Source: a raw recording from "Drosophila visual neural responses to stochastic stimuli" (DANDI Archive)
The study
The authors alter ion channel expression in single cell types of the fly's motion-detection circuit and ask how the timing of excitatory and inhibitory inputs relates to the speed tuning of the direction-selective cells T4 (light edges) and T5 (dark edges). Mi1 and Tm3 both excite T4.

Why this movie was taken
It is one of many recordings collected to compare cell responses between manipulated and control flies. Here a living female fly carries RNAi against the calcium channel cacophony in Mi1, while the neurons imaged are Tm3, expressing GCaMP6f (brighter when calcium rises). One grey panel shows two-photon fluorescence (930 nm excitation) in the optic lobe; no label names the structures in view. Visual stimuli were used in the session, but what was shown during this clip is not stored. The clip is an excerpt of 195 frames, 0 to 59.69 s, about 0.31 s apart, each averaging 4 raw frames; times assume 13 Hz (a header says 3 Hz, taken to be an error). Averaging hides faster changes. Frames are smoothed, appear already motion-corrected (black margins or jumps possible) and have fixed contrast; no bleaching correction was added. Horizontal stripes or uniform flicker are probably stray stimulus light. Scale is not recorded. The clip was not chosen for its content and may be uneventful.

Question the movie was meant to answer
Does Tm3 calcium fluorescence change during the visual session in a fly with this Mi1 manipulation, and if so, where and with what time course?

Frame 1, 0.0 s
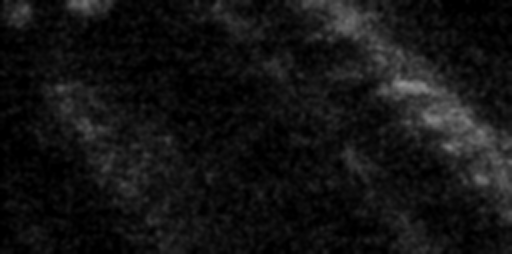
Tm3 neurons are columnar, and each repeats for one point of visual space. From other work, a Tm3 cell body sits outside the medulla, its dendrites lie in medulla layers M1 and M5, its output arbor lies in M9/10 (PMC6845231), and its axon continues to the lobula. L1 releases glutamate, which inhibits Tm3, so light increments that quiet L1 disinhibit Tm3; GABA receptors elsewhere in the circuit are needed as well (PMC6845231). Calcium then rises and, in M10, Tm3 probably releases acetylcholine onto T4 dendrites alongside Mi1 (PMC5435463). Here RNAi lowers the calcium channel cacophony in Mi1, which should weaken Mi1 transmitter release. Tm3 is not the targeted cell, so the recording asks whether its own signals persist or shift when its partner is impaired.

At this moment GCaMP6f outlines layered Tm3 processes. The strongest band is probably the inner, output layer, and the dim parallel band across the field is probably the outer layer: rounded profiles that could be cell bodies lie beyond the dim band, and other flies in this study show cell bodies on that side. Dim patches between them may be the M5 arbors. Brightness combines calcium, indicator level and tissue in focus, so a single frame cannot separate resting signal from a visual response.

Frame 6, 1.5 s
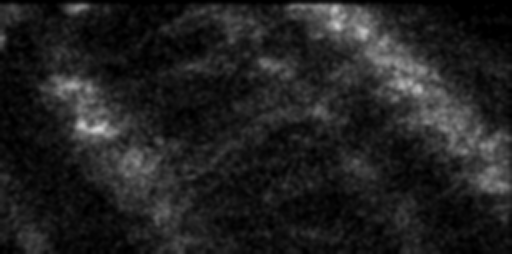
Tm3 fluorescence rises in both layers at once, probably because calcium increases throughout these neurons, but a shift in focus could contribute. The bands stay dim until about 0.6 s, strengthen most clearly by 0.9 s, and remain brighter at 1.5 s. The initially dim band gains most, with two patches, perhaps terminals of neighbouring columns, standing out from 1.2 s. The surrounding dark tissue barely changes, which argues against stray light alone.

Fine processes also become visible crossing between the bands. They are probably Tm3 neurites linking arbors of the same columns, which supports reading the bands as different layers of one population. A light increment that relieves L1 inhibition could raise calcium in both layers together, but the stimulus is unknown.

The caution is that patches in the stronger band change shape and the image margin moves from 0.9 s, so brain motion may have brought different neurites into focus. Whether the signal later decays with the same structures in view would help separate these.

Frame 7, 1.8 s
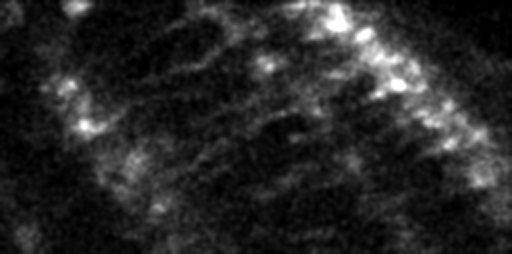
Tm3 arbors in the stronger layer now stand out as separate bright knots, but this last step is probably tissue coming into focus or holding still more than a new calcium response. The diffuse band of 1.5 s breaks into compact patches while several gaps between them stay dark or darken, and the patches do not line up exactly with the earlier ones. The opposite layer sharpens too but gains little overall brightness. A calcium rise throughout Tm3 would be expected to brighten the same structures without redrawing them. Some local calcium increase in the stronger layer remains possible, because its brightest knots gain strongly.

The clearer view supports the columnar reading: several thin, roughly parallel neurites now run between the two layers, as expected if each Tm3 cell links its arbors along its own column. The knots are probably varicosities or arbor branches of individual columns. The earlier rise is a separate matter. The opposite layer had already more than doubled by 1.5 s and holds that level through the change of sharpness, so focus alone does not explain it.

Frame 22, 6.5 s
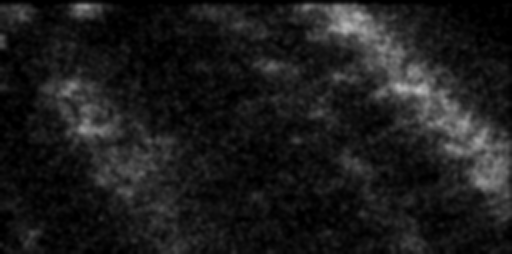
Tm3 calcium probably stays raised for about 5 s, from 0.9 s to about 6.2 s, and is now falling in every compartment. The opposite layer is the steadiest witness: it stays at roughly twice its starting brightness until 5.8 s, and the linking neurites and a bright spot between the layers stay up with it. By 6.5 s the opposite layer has lost most of a third of its brightness, the spot more than half, and the neurites have almost vanished.

A plateau this long outlasts the decay of GCaMP6f, so it implies continuing or repeated calcium entry rather than one brief event. A static light step usually gives a transient Tm3 response (PMC6845231), so if the drive is visual it probably keeps changing, as motion or flicker would.

The stronger layer fluctuates on top of this plateau, dipping at 2.2–2.5 and 4.3 s and peaking at 5.2 s. Its knots return in nearly the same places, so they are stable arbors, and most of this flicker is probably small changes of focus. The 5.2 s peak comes without a gain in the opposite layer, so some extra calcium in the stronger layer is possible.

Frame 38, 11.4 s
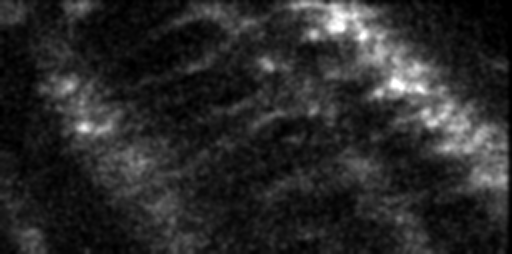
Tm3 fluorescence stays low for about 4 s, then rises in both layers between 10.5 and 11.4 s, which is the best sign so far of a calcium increase across the population. One elongated arbor in the stronger layer keeps its position and tapered side branch throughout. It is already well defined at 10.5 s, while the layer is still dim, and at 11.4 s much the same shape is far brighter. Sharpness alone therefore does not produce the bright state.

Several neurites linking the layers, at most faint at 9.8–10.5 s, become distinct, and arbors in the opposite layer brighten too. A shared depolarization, perhaps from relief of L1 inhibition, could raise calcium in all these compartments within a second. However, the image margin shifts at 11.4 s, so a change of focal plane could also bring in neurites and brighter tissue.

A faint strip of Tm3 processes between the main bands, clearest at 7.4 s, may be an intermediate arbor layer. If the rise is neural, Tm3 remains excitable despite the Mi1 knockdown.

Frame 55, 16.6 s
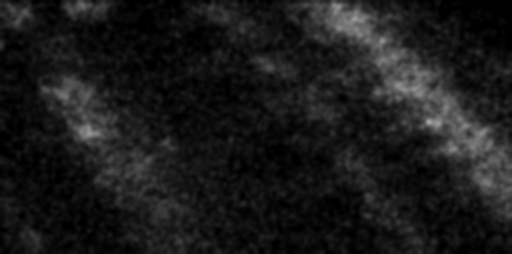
Tm3 fluorescence stays raised for about 5 s, from 11.1 s to 16.3 s, and then falls in all compartments together, most simply because calcium entry stops. The opposite layer holds at about twice its resting brightness throughout, while the stronger layer fluctuates. Between 16.0 and 16.6 s the opposite layer loses about a third of its signal and the stronger layer more than a third, the intermediate spot drops by more than half, and the linking neurites nearly vanish. A fall of this speed suits GCaMP6f losing calcium, and it ends a plateau about as long as the one from 0.9 to 6.2 s.

Focus still matters in the stronger layer. The elongated arbor keeps its tapered side branch from 11.4 to 14.2 s, tightens into two very bright knots at 14.8 s, dims at 15.1–15.7 s, brightens again at 16.0 s and dissolves into a diffuse band at 16.6 s. Falling calcium alone should not erase its outline, so that frame probably combines low calcium with slight blur. The compartments beyond this layer fall too, which blur of one layer would not explain.

The plateau implies continuing or repeated calcium entry in Tm3.

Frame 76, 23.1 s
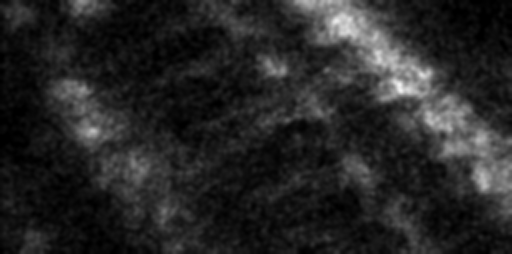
Tm3 calcium probably rises again at 21.2 s, in both layers together, after about 4 s near rest. At 17.8–18.2 s only one arbor in the stronger layer flickers as it sharpens, and it fades by 18.8 s. Then, between 20.9 and 21.2–21.5 s, the opposite layer nearly doubles, the intermediate spot more than doubles, the linking neurites reappear, and the arbor with the tapered side branch in the stronger layer brightens too.

The stronger layer does not hold its first gain. It blurs and dims at 21.8–22.2 s and again at 22.8 s, with a brief recovery at 22.5 s, and brightens strongly only at 23.1 s, while the opposite layer stays up throughout. Voltage should spread along one Tm3 cell far faster than this, and the layer loses its outlines when it dims, so tissue tilt probably hides its calcium for about a second. Layer-specific calcium entry is a less likely alternative.

The three shared rises start at 0.9, 11.1 and 21.2 s, so they repeat about every 10.2 s. A repeated visual stimulus is the likeliest cause, although stimulus times are not available. Unlabelled tissue next to the medulla gains almost nothing, which argues against stray light.

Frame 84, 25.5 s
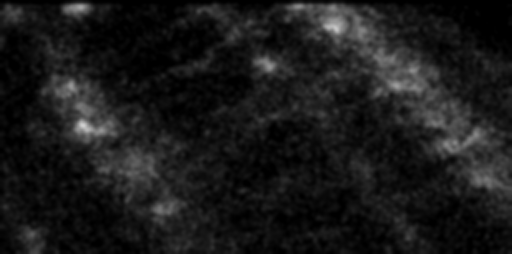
Tm3 neurons remain in the raised state that began at 21.2 s, although the stronger layer loses much of its signal. That layer is brightest at 23.1–23.4 s, drops by 23.7–24.3 s, hovers until 25.2 s and dims again at 25.5 s. Over the same time the opposite layer, its main knot and the intermediate spot stay roughly level, at about twice or more their resting brightness. Calcium is therefore probably still high across the population.

The dimming in the stronger layer could reflect less calcium entry into those arbors, because the arbor with the tapered side branch remains at the same site while it fades. Slight tilt of the tissue is at least as likely: by 25.5 s that arbor is also less distinct, and different linking neurites come into view at 24.6 and 25.5 s. Because Tm3 compartments belong to the same cells, a loss in one layer while the others hold should not be read as the end of the response.

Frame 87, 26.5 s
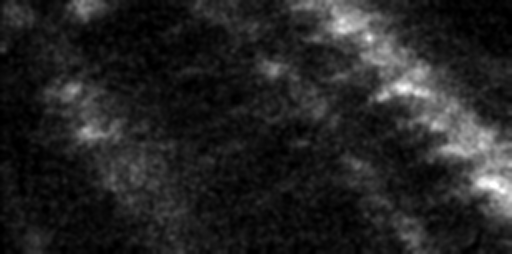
Tm3 arbors in the stronger layer reach a late peak while the raised state of the other compartments begins to end. The stronger layer gains more than half its brightness between 25.8 and 26.5 s. Its arbors sharpen and brighten by 26.2 s, and the opposite layer, the intermediate spot and the linking neurites are then still high. By 26.5 s the opposite layer's main knot and the neurites are dimmer, about 5.3 s after the rise at 21.2 s, so calcium entry is probably stopping on the same schedule as in the two earlier plateaus.

Extra calcium in the stronger layer may contribute, because the arbor with the tapered side branch regains its signal at the same site and a similar late peak appeared at 5.2 s. A tilting focal plane probably adds to the exchange: further along the layer the forked arbor breaks into separate knots and a compact knot becomes an elongated patch, as expected if different neurites enter focus.

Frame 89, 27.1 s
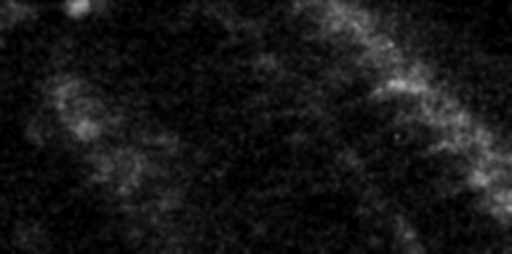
Tm3 fluorescence falls in every compartment over about 0.6 s, ending the third plateau, most simply because calcium entry has stopped and the indicator is unloading. The stronger layer loses nearly half its brightness by 27.1 s, the intermediate spot more than half, and the opposite layer and its main knot about a quarter to a third. The linking neurites fade with them. The stronger layer's fall starts from its late peak, so its loss looks the most abrupt.

The arbor with the tapered side branch dims at 26.8 s and again at 27.1 s but keeps its place and general outline. This dim-but-defined pattern is expected when calcium is pumped out of an arbor that stays in focus, and the speed suits GCaMP6f. A compact knot beyond the opposite layer stays bright, which is not what a general loss of light would give.

The raised state lasted from 21.2 s to about 26.5 s, close to the earlier plateaus in length. The bright episode was thus sustained calcium entry, with smaller changes in the stronger layer on top.

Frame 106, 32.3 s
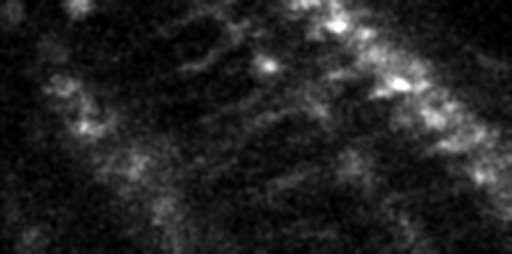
Tm3 calcium probably rises for the fourth time at 31.4 s, after about 4 s at rest, and in both layers at once. The signal is still low at 31.1 s. In the next 0.3 s the stronger layer gains about half, the opposite layer also gains about half, and its main knot and the intermediate spot nearly double. The arbor with the tapered side branch is dim but defined at 30.5 s and much brighter at 31.4 s with the same shape, which favours calcium over focus.

The second step, at 32.3 s, is mainly in the stronger layer and the intermediate spot, while the opposite layer changes little. Many linking neurites sharpen in that frame, so refocusing probably adds to it. Neurite visibility alone is not a sign of refocusing, however: neurites have been faint in each resting period and clearer in each raised one, as calcium in their thin shafts would make them.

The onsets at 0.9, 11.1, 21.2 and 31.4 s are about 10.2 s apart. This regularity makes a repeated visual drive, which Tm3 still follows, more likely than irregular brain movement.

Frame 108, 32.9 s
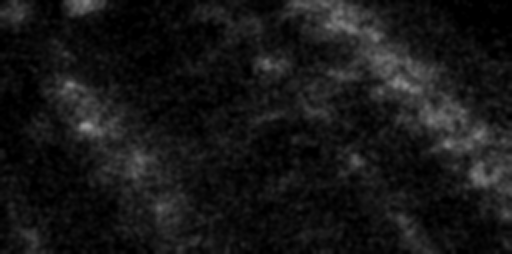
Tm3 fluorescence in the stronger layer drops by nearly half within about 0.6 s, and tissue leaving the focal plane probably explains much of this. The arbor with the tapered side branch loses its brilliant core by 32.6 s and is redrawn as a narrow bar with two spots, then fades to a blurred remnant by 32.9 s. Calcium clearance alone should dim the arbor without reshaping it. The linking neurites thin and the intermediate spot loses about half its signal over the same 0.6 s.

The opposite layer dims by about a quarter but stays clearly above its resting level, and its main knot persists. The rise is also only 1.5 s old, whereas each earlier plateau lasted about 5 s, so this is more likely a dip within the raised state than its end. A real but partial fall in calcium could contribute, since GCaMP6f can follow a change this fast. The dip shows how far focus can alter the stronger layer; it does not count against the shared calcium rise at 31.4 s.

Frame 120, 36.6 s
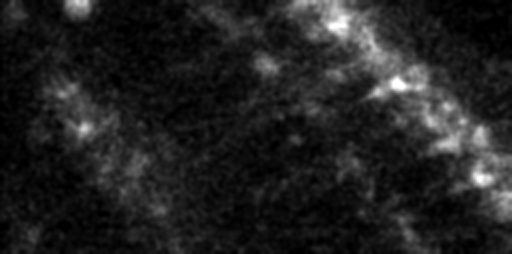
Tm3 fluorescence recovers by 33.2 s and stays raised until 36.6 s, so calcium is probably high through most of this interval. The opposite layer holds near twice its resting brightness, the intermediate spot is mostly two to three times its own, and the linking neurites stay visible, clearest at 34.8 s. The stronger layer dips once, at 34.2–34.5 s, losing its outlines as it dims, while the opposite layer barely changes; that dip is probably a brief loss of focus.

The stronger layer then brightens at 36.6 s without a matching gain in the opposite layer or the intermediate spot. The arbor with the tapered side branch is a soft, elongated patch at 36.0 s; by 36.6 s it has a compact, brilliant core and a distinct branch. Because shape and brightness change together, refocusing probably contributes. A similar late peak in this layer came at 5.2 and 26.5 s, near the end of those plateaus, so extra calcium confined to this layer is also possible.

The plateau begun at 31.4 s has now lasted about 5.2 s, as the earlier ones did, which fits the 10.2 s cycle.

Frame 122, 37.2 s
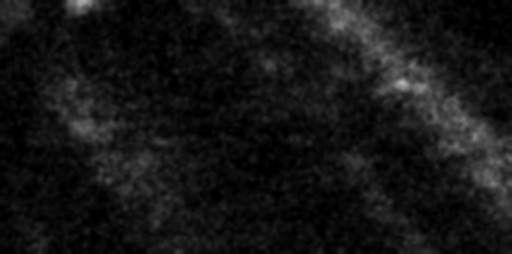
Tm3 fluorescence falls in every compartment within about 0.6 s, ending the fourth plateau, probably because calcium entry stops. The stronger layer loses nearly half its brightness, the opposite layer about a third and its main knot more than a third, the intermediate spot more than half, and the linking neurites fade. The fall comes about 5.5 s after the rise at 31.4 s, matching the earlier cycles, and its speed is compatible with GCaMP6f.

The stronger layer drops from its late peak at 36.6 s, and refocusing shapes part of that loss. By 36.9 s the arbor with the tapered side branch has lost its compact core and most of that branch, leaving a narrow bar, while neighbouring knots merge into a diffuse band. At 37.2 s the arbor is again resolved at the same site as two spots with a faint trace of its branch, yet it is far dimmer than at 36.6 s. Partial refocusing without recovery supports lower calcium.

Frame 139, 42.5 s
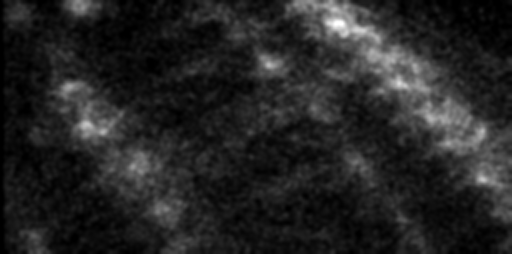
Tm3 neurons rest for about 4 s, with the signal lowest around 40.6–41.2 s, and calcium then probably rises in both layers between 41.5 and 42.5 s. The intermediate spot brightens first in view, at 41.5 s, with a modest gain in both layers. By 41.8 s the opposite layer has doubled and its main knot more than doubled, and by 42.5 s the stronger layer has more than doubled as well. The linking neurites reappear at 41.8 s.

The arbor with the tapered side branch is dim but recognisable at 39.1 s, faint at 40.6 s, and brighter from 41.5 s at the same site. Refocusing probably adds to the last step, when the arbor becomes less distinct from its neighbours and knots resolve in the opposite layer. The compact knot beyond that layer also brightens, from 41.8 s; a rounded neighbour nearer the corner barely changes, which argues against stray light.

This fifth rise comes about 10.2 s after the fourth. The cycle of roughly 5 s raised and 5 s at rest therefore continues, as a repeated visual drive would produce. Movement locked to the same clock is not excluded, but it would have to brighten every compartment together.

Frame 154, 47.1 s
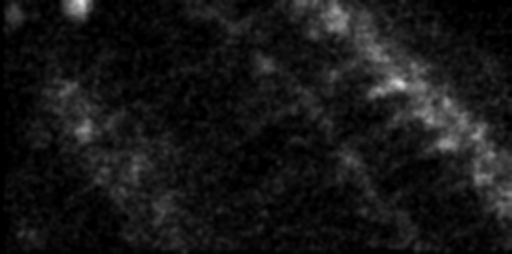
Tm3 calcium probably stays high until about 46.5 s and then falls in every compartment, completing the fifth plateau. The stronger layer dips at 43.7–44.0 s while the opposite layer's knot and the linking neurites sharpen, which shows tilt or focus at work. All compartments dim at 45.5 s, though they stay above rest, and all recover by 46.2 s, when the stronger layer, the intermediate spot, the opposite layer and the neurites are all bright.

At 46.2 s much the same neurites and knots are in view as at 43.1 s. The opposite layer is about as bright as then, while the stronger layer and the intermediate spot are brighter. As at 5.2, 26.5 and 36.6 s, the stronger layer thus peaks just before the plateau ends, which may reflect extra calcium in that layer, though tilt could mimic it.

By 47.1 s the opposite layer has lost half its brightness, the stronger layer nearly half and the spot more than two thirds. The arbor with the tapered side branch is dim but keeps its branch, as expected if calcium is cleared from an arbor still in focus, and the linking neurites fade with it.

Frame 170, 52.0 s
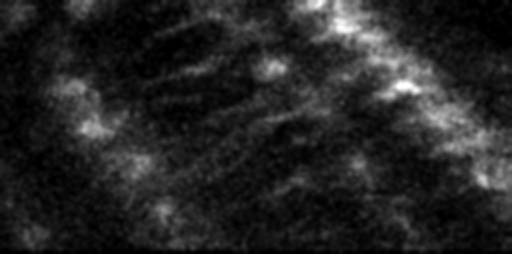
Tm3 calcium probably rises again at 51.7–52.0 s, in every visible compartment, after about 4 s at rest. At 48.6 s the stronger layer is a featureless band, so some of its low signal there reflects lost focus, but its arbor is recognisable again from 49.2 s without the layer brightening. At 51.4 s the arbor and branch are clear yet dim. The opposite layer starts up at 51.7 s, and by 52.0 s both layers have about doubled and the intermediate spot has more than tripled.

At 52.0 s the arbor and its side branch look much as they did at 47.1 s and 51.4 s, yet far brighter, which favours calcium over sharpness. The linking neurites reappear with the rise, as in each earlier cycle, so their return is better read as calcium in thin shafts than as a shift of plane. The compact knot beyond the opposite layer changes little at first.

This is the sixth rise, at the time the 10.2 s cycle predicted. A repeated visual drive that Tm3 still follows despite the Mi1 knockdown is now the likeliest explanation, although the stimulus itself is not recorded.

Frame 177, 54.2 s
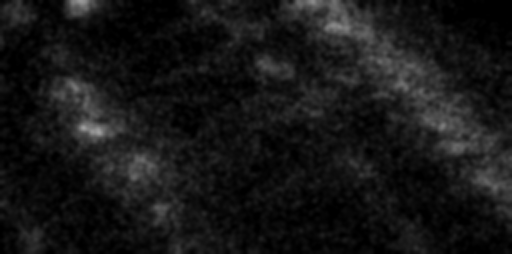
Tm3 fluorescence stays high for about 1.5 s and then dips strongly in the stronger layer between 53.5 and 54.2 s, probably because tissue leaves focus, with any fall in calcium hard to separate. Until 53.5 s the arbor with the tapered side branch remains bright at the same site despite small changes in shape, so the 52.0 s rise was more than a momentary pass through focus. By 53.8 s the arbor is a dim, narrow bar, and by 54.2 s it has dissolved into a diffuse band, more than falling calcium alone should do.

The linking neurites thin and the intermediate spot loses nearly half its signal. The opposite layer dims only by about a fifth and stays well above rest, with its main knot still bright. Earlier plateaus lasted about 5 s and this one is little more than 2 s old, so the raised state has probably not ended. Unequal calcium between Tm3 layers remains possible, but a tilting plane explains this pattern more simply.

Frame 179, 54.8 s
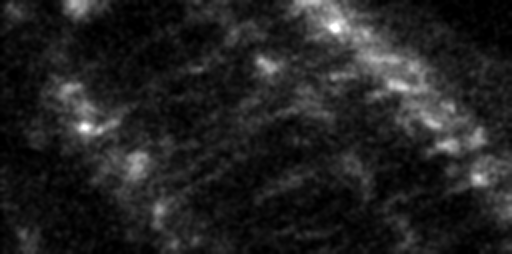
Tm3 arbors in the stronger layer recover within about 0.6 s, probably mainly because tissue returns to focus while calcium is still raised. At 54.5 s the layer is only modestly brighter and still grainy; by 54.8 s it resolves into separate knots with dim gaps between them. The arbor with the tapered side branch re-forms at its usual site, which supports the 54.2 s reading that it had left the focal plane.

Other compartments sharpen together. The opposite layer's main knot tightens to a point and gains a fine process directed toward the stronger layer, the intermediate spot becomes compact, and many linking neurites reappear. The compact knot beyond the opposite layer brightens too.

Both layers are back near their brightness at 52.0–53.5 s. The 54.2 s frame was thus a dip within the sixth plateau, and the population is still in its raised state 3 s after onset.

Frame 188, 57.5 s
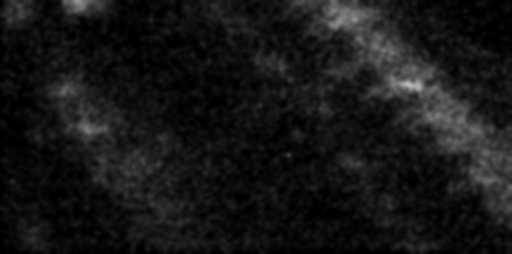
Tm3 calcium probably stays high until about 56.6 s and then falls in all compartments, ending the sixth plateau. The stronger layer dims and blurs at 55.4 s, sharpens at 55.7 s and softens at 56.0–56.3 s, so focus is still wavering, but the opposite layer stays at about twice its resting level throughout.

At 56.6 s the stronger layer nearly doubles within one frame while the opposite layer hardly changes, although many of the same linking neurites and knots are in view as at 55.7 s. This repeats the late peaks at 36.6 and 46.2 s. Calcium entering mainly that layer late in the raised period would explain it, though tilt could mimic it.

By 57.5 s the stronger and opposite layers have lost nearly half their brightness and the intermediate spot more than half, and the neurites have gone. The arbor narrows to a bar with two spots as at 32.6 s, so some tissue movement accompanies the fall. The compact knot beyond the opposite layer dims more slowly than the arbors, as a cell body clearing calcium slowly might.

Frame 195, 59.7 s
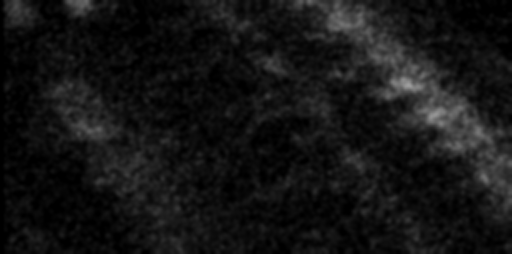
Tm3 neurons stay in their low-fluorescence state, probably with calcium near baseline, and the small fluctuations do not amount to a new response. At 59.1 s the arbor with the tapered side branch comes back into clear focus, yet it is far dimmer than in the peak at 56.6 s. Dim while sharp again suggests that low calcium, not only blur, contributes to these quiet periods. The whole field is fainter at 59.4 s, and the slight recovery in the stronger layer by 59.7 s is within that flicker. The opposite layer ends diffuse, and few linking neurites are visible.

This quiet stretch fits the 10.2 s cycle, whose next rise would fall about 2 s after the clip. Tm3 fluorescence has changed six times in the same way: raised for about 5 s in all layers together, then at rest for about 5 s. Tm3 therefore probably remains active, and probably visually driven, despite the Mi1 knockdown. Without stimulus times the response cannot be tied to a particular stimulus, and one fly cannot show whether the knockdown changed its size or timing.

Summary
Tm3 neurons are columnar ON-pathway cells. From other work, light quiets L1, which relieves Tm3 of inhibition; Tm3 calcium rises, and its terminals excite T4 alongside Mi1. Here Mi1 carries cacophony RNAi, while GCaMP6f reports calcium in Tm3.

Tm3 arbors form a stronger layer, a dimmer opposite layer and a faint intermediate strip, joined by thin neurites that probably run along columns. The stronger layer is probably the inner output layer (M9/10), the intermediate strip M5 and the opposite layer the outer M1 region, because probable cell bodies lie beyond the opposite layer.

All these compartments rise together at about 0.9, 11.1, 21.2, 31.4, 41.7 and 51.8 s, stay raised for about 5 s, and fall together from about 6.2, 16.3, 26.5, 36.7, 46.5 and 56.8 s. The period is about 10.2 s. The stronger layer flickers on each plateau as focus wavers, and in five of six cycles it is brighter just before the fall.

Calcium is the likeliest cause of the cycle. Sharpness is about equal in raised and resting periods, one branched arbor is seen both dim and bright with a similar outline, and the falls have a time constant of about 0.3–0.7 s, as expected for GCaMP6f.

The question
Yes, Tm3 fluorescence changes, repeatedly and reversibly, in all visible layers. A square cycle of about 5 s raised and 5 s at rest describes some 80% of the variation in the opposite layer and half of that in the stronger layer. On average the opposite layer is about 1.9 times its resting brightness when raised, the intermediate spot 2.5 times and the stronger layer 1.6 times. Much of each rise comes within about 0.3–0.6 s, apart from the third, where the stronger layer blurs and reaches full brightness only at 23.1 s. Focus accounts for much of the faster flicker, as at 32.9 and 54.2 s.

The likeliest cause is a repeated visual stimulus. An unmanipulated control fly and another Mi1-knockdown fly from the same study show about the same 10.2 s cycle, which unrelated brain movements would not share. Unlabelled tissue hardly changes, so stray light is not the explanation. What was shown is not stored, and one fly with its own contrast scale cannot show whether the knockdown changed response size or timing.

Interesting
1. Tm3 stays raised for about 5 s. In other work a 5 s light flash gives a transient Tm3 response (PMC6845231), so the stimulus may keep changing, as motion or flicker does, or the knockdown may alter adaptation. Confidence: high for the plateau, low for its cause. Test: align traces with the stimulus and compare steps with flicker in knockdown and control flies.

2. The stronger layer often peaks just before the plateau ends (5.2, 26.5, 36.6, 46.2 and 56.6 s) without a matching late rise in the opposite layer. Another knockdown fly shows a similar late peak. It could be output-layer calcium entry in a later stimulus phase, or tilt. Confidence: low to moderate. Test: image both layers volumetrically with a calcium-insensitive red marker in Tm3.

3. A compact knot beyond the opposite layer follows the cycle slowly, building over about 4 s and decaying with a time constant near 2.4 s. It may be a Tm3 cell body, where calcium clears slowly. Confidence: moderate for slow kinetics, low for identity, because the knot is cut by the image edge. Test: trace single labelled Tm3 cells through a z-stack.

